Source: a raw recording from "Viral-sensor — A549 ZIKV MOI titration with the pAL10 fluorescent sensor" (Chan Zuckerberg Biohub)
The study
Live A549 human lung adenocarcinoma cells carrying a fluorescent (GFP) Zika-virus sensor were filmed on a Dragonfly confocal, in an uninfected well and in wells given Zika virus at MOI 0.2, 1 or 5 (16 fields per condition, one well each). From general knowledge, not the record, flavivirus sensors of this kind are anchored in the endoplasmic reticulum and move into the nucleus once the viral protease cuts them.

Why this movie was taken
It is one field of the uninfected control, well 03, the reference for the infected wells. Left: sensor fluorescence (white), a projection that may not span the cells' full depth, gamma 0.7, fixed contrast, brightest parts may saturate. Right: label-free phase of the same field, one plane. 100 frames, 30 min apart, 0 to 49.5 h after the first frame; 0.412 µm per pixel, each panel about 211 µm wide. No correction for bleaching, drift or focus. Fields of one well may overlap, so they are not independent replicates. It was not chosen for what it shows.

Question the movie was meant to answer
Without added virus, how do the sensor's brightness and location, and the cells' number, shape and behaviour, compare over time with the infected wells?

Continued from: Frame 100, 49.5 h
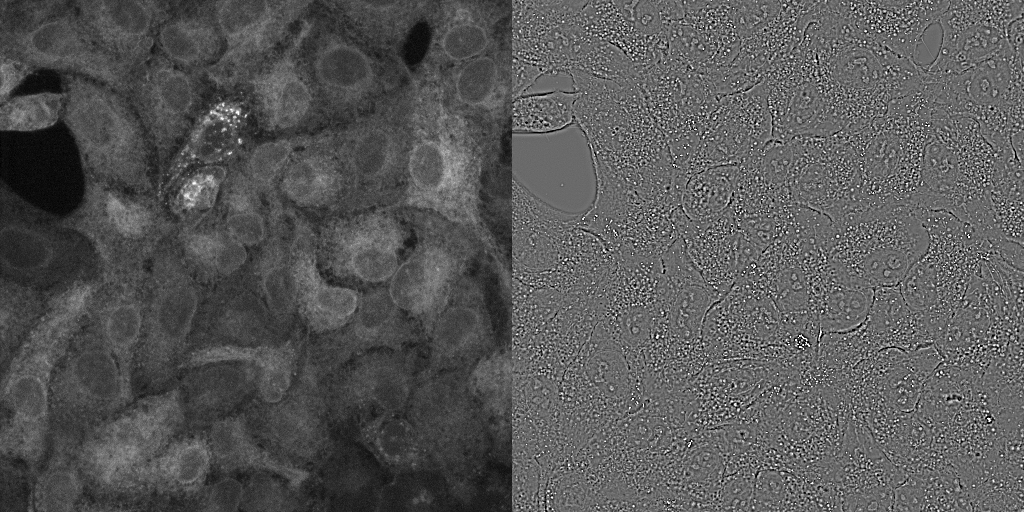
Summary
These uninfected A549 cells made an ER-held sensor and kept cycling, crawling and spreading. At 0 h, sensor filled a lacy cytoplasmic network and rimmed many nuclei. Four cells divided within 2.5 h, with further divisions around 7–9 h and 13–18.5 h, often between 21.5 and 29 h, and again from 39 h. In the better-resolved mitoses, sensor became patchy around a dark centre, probably chromosomes excluding ER, then rimmed daughter nuclei within about 0.5–2 h. Retraction fibres marked vacated ground, which daughters and neighbours re-covered.

Migration joined the early islands into a network by 11 h, and lamellae filled gaps that contraction and division kept reopening. Sensor-bearing cells covered about 30% of the field at 0 h and 94% by 36 h; the large left-hand opening shrank from about 4,000 µm² at 24 h to 1,000 µm² at 49.5 h. From about 40.5 and 44 h, two neighbouring cells reorganised sensor into bright puncta or coarse membranes. No death was clearly seen; the refractile, lobed cells that could be followed resolved as divisions.

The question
This movie answers the control half. Sensor stayed mainly cytoplasmic and perinuclear, with most nuclei darker inside (0, 15, 31.5, 49.5 h). Visible cells rose from roughly 15 to 40 or more by eye, through division and immigration, and became a crowded, mostly spread sheet. Typical sensor brightness held steady from 10 to 38 h, then fell by about a sixth by 46–49.5 h. A second uninfected field of this well also dimmed, so bleaching, focus or falling expression must be separated from infection. Some nuclei stayed pale, so slight background release is not excluded.

One MOI 5 field gives a partial comparison. There, compact, very bright, nucleus-sized patches rose from 0–1 through 13.5 h to about 20 at 31.5 h, against 0–6 in the two uninfected fields at any time, and covered area fell from 78% at 18 h to 40% at 49.5 h. This fits nuclear release followed by cell loss, but the patches were not checked against a nuclear marker. Single fields at MOI 0.2 and 1 showed no clear rise in patches above control, and their covered area fell only slightly late. This is one field per infected condition, without cell-by-cell nuclear quantification.

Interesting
1. Two adjacent cells formed sensor puncta or coarse, bright membranes from 40.5–44 h and kept them to 49.5 h. Followed by eye, they probably come from different divisions, near 23.5 and 29 h, so they are unlikely to be sisters. Another cell with finer puncta divided at 42 h, so puncta alone are not terminal. ER stress, autophagy or sensor aggregation are possible. The change is clear; its cause is uncertain. Co-image LC3, LAMP1 and an independent ER marker.

2. Compact cells and some new daughters had pale or partly covered nuclei, and several cleared on spreading (18–20 h and 29–31.5 h). Overlying ER could therefore mimic mild activation. I am fairly confident for those that cleared, less so for persistently pale ones. Test with z-stacks, a nuclear marker and an uncleavable sensor.

3. About ten divisions fell between 21.5 and 29 h, but only about two, near 32 and 35 h, between 29.5 and 38 h, although there were more cells by then. Partial synchrony after plating, shared lineage or crowding is possible. Confidence is low, given few cells and missed edges. Track lineages across all 16 fields with a FUCCI reporter, and compare with randomised division times.

